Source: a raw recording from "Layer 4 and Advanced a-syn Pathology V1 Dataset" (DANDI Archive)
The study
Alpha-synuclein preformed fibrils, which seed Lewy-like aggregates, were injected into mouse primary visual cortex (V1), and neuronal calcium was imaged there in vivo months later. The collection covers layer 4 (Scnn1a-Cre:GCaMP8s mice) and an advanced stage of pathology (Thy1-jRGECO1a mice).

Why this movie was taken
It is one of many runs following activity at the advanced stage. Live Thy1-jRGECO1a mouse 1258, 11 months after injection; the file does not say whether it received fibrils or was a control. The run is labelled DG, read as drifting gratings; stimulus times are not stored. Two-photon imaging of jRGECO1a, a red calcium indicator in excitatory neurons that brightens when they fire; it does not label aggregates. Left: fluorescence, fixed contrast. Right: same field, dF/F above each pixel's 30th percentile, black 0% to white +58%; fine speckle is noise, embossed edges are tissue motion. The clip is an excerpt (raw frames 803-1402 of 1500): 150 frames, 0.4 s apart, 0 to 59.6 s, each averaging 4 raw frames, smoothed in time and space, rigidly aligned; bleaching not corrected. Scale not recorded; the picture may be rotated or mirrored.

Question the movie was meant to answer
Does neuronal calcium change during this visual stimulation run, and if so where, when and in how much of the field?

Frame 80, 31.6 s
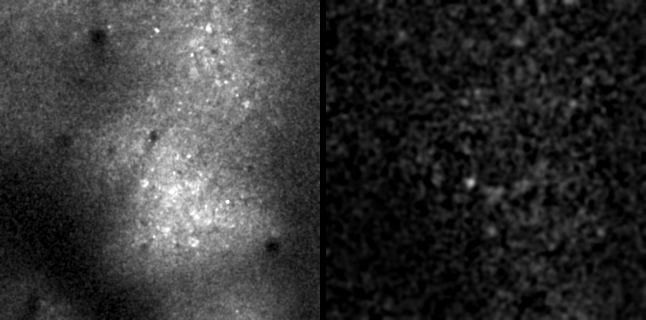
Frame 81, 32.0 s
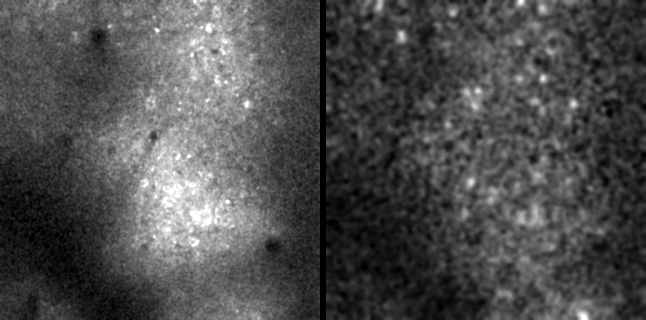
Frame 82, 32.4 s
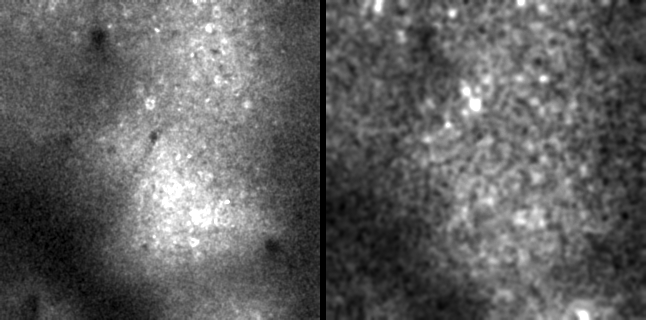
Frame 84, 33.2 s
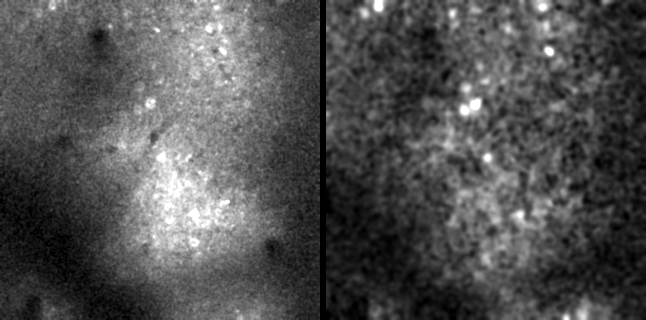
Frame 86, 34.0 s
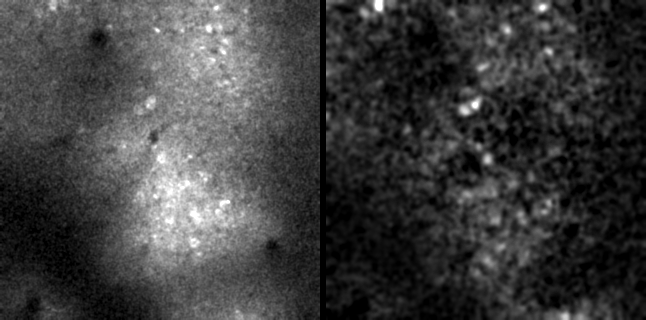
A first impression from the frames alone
The active set switches at the large wave and partly switches back about 20 s later, at two separate places. Seen: the flank element is bright or raised in many sampled frames from 0 to 32 s, not clearly active in the sampled frames from 33 to 54 s, and active again at 57.6 s. A nearby ringed cell is strong at 38.8-42.4 s instead. Above the vessel, the soma of 32.4-40.8 s lies slightly to one side of a spot active at 1.6 s, faintly at 25.2 s, and again at 55.6-59.6 s. The two substitutions have different offsets and the vessel stays put, so a simple sideways shift cannot explain both. Inference: either the plane moved in depth for about 20 s and sampled different cells, or the wave left the network in another state that recruited different neurons. The depth reading is stronger because anatomy also changes subtly after 34 s, but the state reading would be biologically more interesting.

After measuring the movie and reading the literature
Two neighbour pairs alternate, perhaps from tissue shift
In one recording, after the whole field briefly brightened, one regularly flashing neuron paused for about 12 seconds while a nearby neuron flashed twice, and small still structures changed for the same few seconds, so a slight tissue shift may have brought different cells into view.

The cause cannot be tested here: depth needs a z-stack, network state needs behaviour, stimulus drive needs grating times, and the record has none. What follows concerns four profiles at two sites, around one wave, in one of five testable clips.

The cells are distinct. The flank cell flashes every 2.4-5.6 s until 32.0 s, is nearly silent for 12.4 s, then resumes at 44.4 s. Its ringed neighbour flashes strongly at 39.2 and 42.4 s. Above the vessel the left soma lights during the wave and until about 42 s, while the right profile, some 7 px away, is active early and late. Lateral residuals are below 0.4 px at both sites. The reader's timing was wrong: sampled stills missed flank events at 44.4, 49.6 and 53.6 s. The ring had fired weakly before, and the sites do not start or end together.

The population does not switch back. Seven of 66 sites are off-then-back (null 5.6, p=0.33); 19 of 66 are raised only in the middle (null 12.2, p=0.03), an excess also present in two other clips. Yet the flank's pause is unusual for its own rhythm (gamma P<=0.0002), though not for random intervals (P about 0.55). That counts against my earlier reading of simple independent firing.

Still structures changed too. Around the soma site, 14 puncta well away from the somata correlate 0.89-0.96 with the earlier pattern, fall to 0.66 at 40 s, and return to 0.96 at 49 s. Several halve and recover; one brightens. This matches the left soma's active period and favours a local shift of plane. Against it, the correlation falls again after 53 s with right soma and flank active; the flank site's texture changes much less; and at about 4-7 s a puncta pattern as displaced as the middle epoch coincided with flank and right-soma events. Field-wide, the pattern changes slightly at the wave and stays changed, but one puncta selection shows no step. Somata should also lose less signal than puncta in a small axial shift (PMC7318612).

I now put a plane change contributing at least at the soma site at 50%, ordinary or stimulus-dependent firing at 35%, and a network-state change at 15%. The sites may have different causes. Averaging and smoothing blur timing by about a second but cannot make a 12 s pause; rigid alignment leaves depth uncorrected. The mouse's treatment is unknown, so nothing bears on synuclein.

The ingredients are in print: axial motion mimicking activity in V1 (PMC7318612), neurons switched off while others switch on during gratings (PMC11015011), and state-dependent responses (PMC9481246). Only this single instance is left as new.

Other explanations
A. Ordinary independent or stimulus-dependent firing (about 35%). FOR: sites asynchronous; off-then-back sites at chance; V1 cells are commonly grating-selective (established). AGAINST: flank's pause is unlikely under its own regular rhythm (P<=0.0002); on-only excess (p=0.03); texture changes coincide at the soma site. Field autocorrelation is weak in this clip (0.08 at 4.0 s, 0.14 at 8 s), so stimulus pacing is not shown.
B. Network or arousal state recruits different cells (about 15%). FOR: field brightening at 32-34 s; flank pause; on-only excess; return index above null. AGAINST: no population return, asynchronous ends, no behaviour record; on-only excess with p<0.05 also occurs in two other clips (0.043, 0.000), and sliding the window gives similar or larger on-only counts elsewhere (up to 20 of 57, 26 of 118, 41 of 126). In the main clip the count peaks at window start 32.8 s (22 of 66).
C. Lateral movement: excluded at these offsets (<0.4 px).
D. Display, bleaching, averaging or excerpting: traces use decoded fluorescence with local reference, not the dF/F panel. Four-frame averaging and 1-2-1 smoothing blur timing by about 1 s but cannot create a 12 s pause; rigid alignment leaves depth uncorrected. The excerpt limits the test to one wave, and 8-bit saturation clips the brightest pixels. My earlier 26% puncta contrast loss at 32-34 s is half normalisation by the brightened field: 13% without it.

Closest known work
Nearest: PMC7318612 (opened, passages): mouse V1, gratings and locomotion; axial shifts of several microns alter apparent calcium signals. Same: plane motion as a confound. Differs: z measured with a reference volume, boutons; it says somata change relatively little, which counts against depth for whole cells here.
PMC11015011 (opened, passages): V1 L2/3, gratings; some neurons activated while others are inactivated, more strongly in running. Differs: hundreds of cells, known stimuli.
PMC9481246 (opened, passages): behavioural state changes V1 population responses to repeated stimuli. Differs: electrophysiology, measured pupil/running.
PMC8643497 (opened, passages): fibril-seeded mice, S1: raised activity and synchrony; no cell swapping in passages read.
PMC8376248 (not opened, abstract opening): stable and transient V1 ensembles.
Left as new: only this single unexplained instance.

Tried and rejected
Cross-validated background projection too attenuated to use. Texture spiking as positive control: 15-20% replacement raises the mid-pre score from 0.171 to 0.216-0.249, 5% does not, so small plane changes could be missed. Puncta index not reproducible inside the mid epoch and non-zero in pre-wave nulls (0.04-0.34), so no depth trace is claimed. Exponential P=0.84 in a check used the 8.4 s gap after the 0.37 blip; a check replaces it. Field match to same-mouse clips failed. Period folding not run: weak autocorrelation here.

